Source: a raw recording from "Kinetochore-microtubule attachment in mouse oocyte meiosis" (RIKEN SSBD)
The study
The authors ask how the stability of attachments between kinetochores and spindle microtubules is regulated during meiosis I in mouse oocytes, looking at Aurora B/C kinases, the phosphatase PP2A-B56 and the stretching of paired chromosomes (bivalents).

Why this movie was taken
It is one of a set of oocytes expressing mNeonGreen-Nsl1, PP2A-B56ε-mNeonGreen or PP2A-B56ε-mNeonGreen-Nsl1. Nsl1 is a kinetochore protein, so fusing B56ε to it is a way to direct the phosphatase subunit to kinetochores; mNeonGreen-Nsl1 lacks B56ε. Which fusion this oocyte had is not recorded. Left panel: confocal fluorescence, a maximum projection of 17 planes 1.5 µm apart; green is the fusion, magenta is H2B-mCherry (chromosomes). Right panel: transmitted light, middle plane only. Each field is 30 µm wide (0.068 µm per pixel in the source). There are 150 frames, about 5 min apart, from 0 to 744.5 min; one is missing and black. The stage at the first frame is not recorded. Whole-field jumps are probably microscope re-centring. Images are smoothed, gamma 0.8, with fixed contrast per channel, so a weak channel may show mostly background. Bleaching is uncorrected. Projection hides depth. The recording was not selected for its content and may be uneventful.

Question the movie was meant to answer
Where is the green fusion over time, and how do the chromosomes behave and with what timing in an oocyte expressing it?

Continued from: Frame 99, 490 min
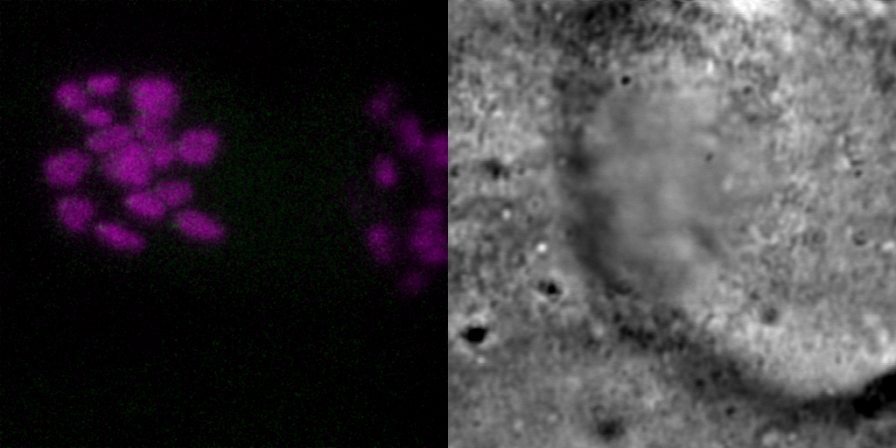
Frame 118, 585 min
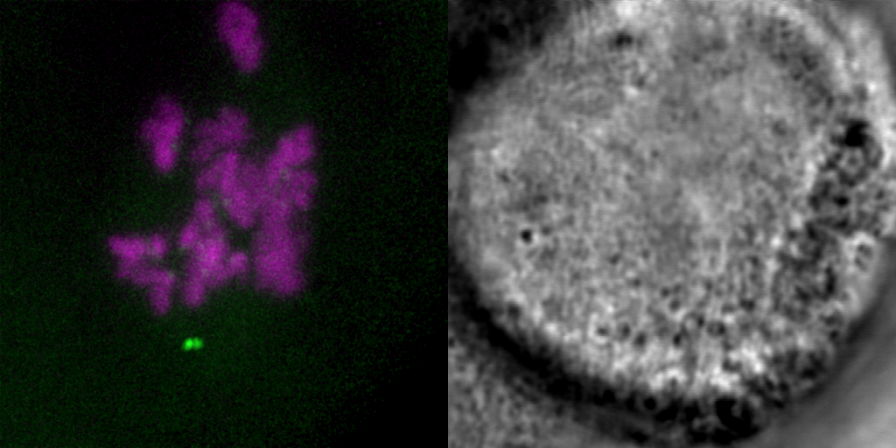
The oocyte moves out of anaphase I and apparently into prometaphase II without rebuilding a nucleus. The followed chromosome set first packs into a ring-like disc about 9 µm across at 505 min, slightly smaller by 520 min. No nucleus or nucleoli reform, as expected when Cdk1 activity falls only partly between meiotic divisions. By 555 min separate chromosomes re-emerge, and by 585 min several forked or lobed ones are scattered over about 20 µm, one well away from the rest. A new spindle may be pushing them apart; there is no plate.

A second chromatin mass comes back into the field at 530 min and later overlaps the first, preventing a count. It probably belongs to the first polar body. The bulge and infolded boundary at 505-520 min support extrusion, but the later rounded outline, nearly 28 µm across, does not prove which compartment holds which set.

Fusion puncta remain on the followed chromosomes at 490-500 min, blur together while the set is packed at 505-520 min, and are separate again by 535-560 min, so kinetochores probably keep some fusion between divisions. A much brighter spot, sometimes double, appears away from H2B at 495 min and persists intermittently, probably as an aggregate.

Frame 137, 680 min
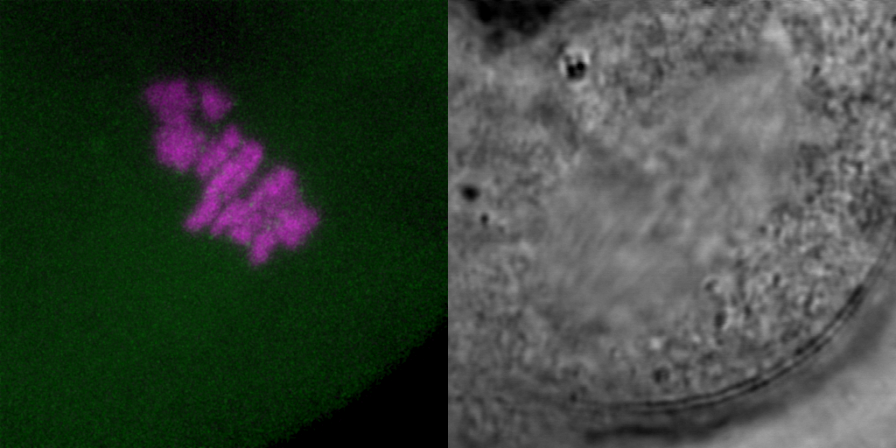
The oocyte builds a meiosis II spindle and gathers its chromosomes into a metaphase II-like band. Through 600-615 min they lie in a loose ring with an outlier, as expected around an early microtubule mass. By 630 min they begin to align, and by 650 min form a band about 15 by 5-6 µm, much sooner than in meiosis I. Many are parallel rods lying along fine streaks in a long, organelle-poor spindle zone, suggesting that sister kinetochores now face opposite poles. One end remains clustered and uneven.

The band persists to 680 min without sister separation. Mouse eggs normally arrest here because Emi2 restrains APC/C; 30 min is too short to prove arrest.

The rounded outline at 585 min was probably the overlying first polar body: it moves away with the second chromatin mass and bright spot by 615 min, leaving the followed set in the oocyte.

The diffuse fusion climbs several-fold between 585 and 650 min, while H2B on the chromosomes stays about as bright, so new synthesis or reduced degradation is more likely than a simple change in depth. Sparse, dim puncta remain on the chromosomes through about 650 min, then become hard to pick out of this rising background. The construct remains unidentified.

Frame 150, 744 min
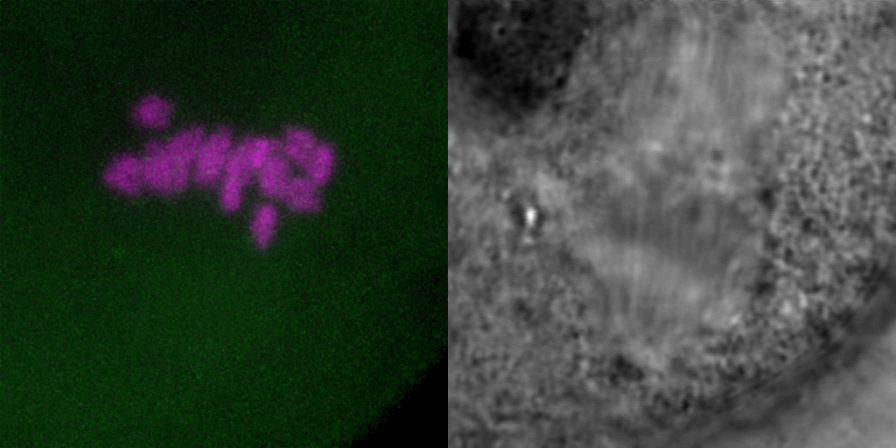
The oocyte holds its meiosis II chromosomes in a metaphase II-like state, with no sister separation about 95 min after the band first formed. That longer stay strengthens the case for Emi2-dependent arrest, although the movie ends too soon to prove it.

The spindle turns as a unit: the band, still about 15 µm long, swings by roughly 35°, and the streaked, organelle-poor zones on both sides turn with it. A cytoplasmic granule circles in the same direction, so cytoplasmic flow or rolling of the oocyte probably contributes.

Alignment stays imperfect. One chromosome body repeatedly leaves and rejoins one side of the band, while another stands off the opposite side from 720 min, nearly touches it at 735 min and is separate again at 744 min. Unbalanced or still-changing attachments could explain this; single chromatids cannot be excluded. The diffuse fusion stays high, and by 744 min no kinetochore puncta stand out from it; any still present may simply be too dim. The construct remains unidentified.

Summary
The oocyte completes meiosis I and builds a meiosis II spindle. At 0 min it is in prophase I, with chromatin around two nucleoli. The germinal vesicle breaks down at 45-50 min. Bivalents condense by about 75 min, then spread, probably pushed by a growing microtubule ball, and 20 can be traced by 110-140 min. Microtubules must then connect homologous kinetochores to opposite poles, while chiasmata resist and create tension. Elongation along a shared axis begins around 215-235 min, before alignment, and a broad band forms by 375 min but never tightens into a lasting plate. Homologues separate between 475 and 480 min, presumably through separase. A bulge and infolding at 485-520 min, and a second chromatin mass later moving away, indicate polar body extrusion. The retained chromosomes scatter without reforming a nucleus, then make a metaphase II-like band by 650 min. Sisters remain together to 744 min, consistent with, but not proving, Emi2-dependent arrest.

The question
The movie answers the localisation well, the effect only partly. The fusion occupies presumed chromocentres at 0 min, spreads over chromatin at 35-40 min, fills the nucleus at 45 min and mostly leaves chromatin by 60 min. Discrete puncta follow: about 25 at 65 min, 33 at 110 min and 40 from 200 min, as expected for two kinetochore units on each of 20 bivalents. They sit at opposite ends of stretched bivalents and at some poleward tips in anaphase, so kinetochore localisation is very likely. Dim puncta persist into meiosis II but are lost in diffuse signal by 744 min. Anaphase I starts a little over seven hours after envelope breakdown, against roughly 5 to 6.7 hours in three other oocytes of this mixed set. Their bands just before anaphase were also broad (about 10-15 µm long along the spindle, against 15 µm here), so a loose plate is not distinctive. Congression of poleward bivalents at 330-360 min argues against their attachments being irreversibly locked. With the construct unknown in all four, none of this can be attributed to B56ε.

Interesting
First, the fusion floods the nucleus before the envelope is lost. Its nucleoplasmic level goes from 0.8 times the cytoplasmic level at 0 min to 1.3 times at 45 min, while chromatin also gains and then loses signal. Nuclear import followed by loss of HP1 binding as mitotic kinases activate is a guess. Test it with a Cdk1 or Aurora inhibitor and an HP1-binding mutant.

Second, diffuse fusion fades until it is nearly absent at 470 min, then rises from about 505 min and fills the cytoplasm by 650-744 min. Bleaching cannot explain recovery. H2B is similarly bright at 450 and 650 min, which weakens a change in depth as the cause, and another oocyte of the set shows a similar fall and recovery. New synthesis or reduced degradation after anaphase is likely but unproven. Whole-oocyte fluorescence with a translation or proteasome inhibitor would distinguish these.

Third, at 744 min two small bodies lie off opposite sides of the meiosis II band. They could be uncongressed chromosomes or single chromatids from early sister separation in meiosis I. Their position is clear; their identity is not. Chromosome spreads with centromere counts would tell.

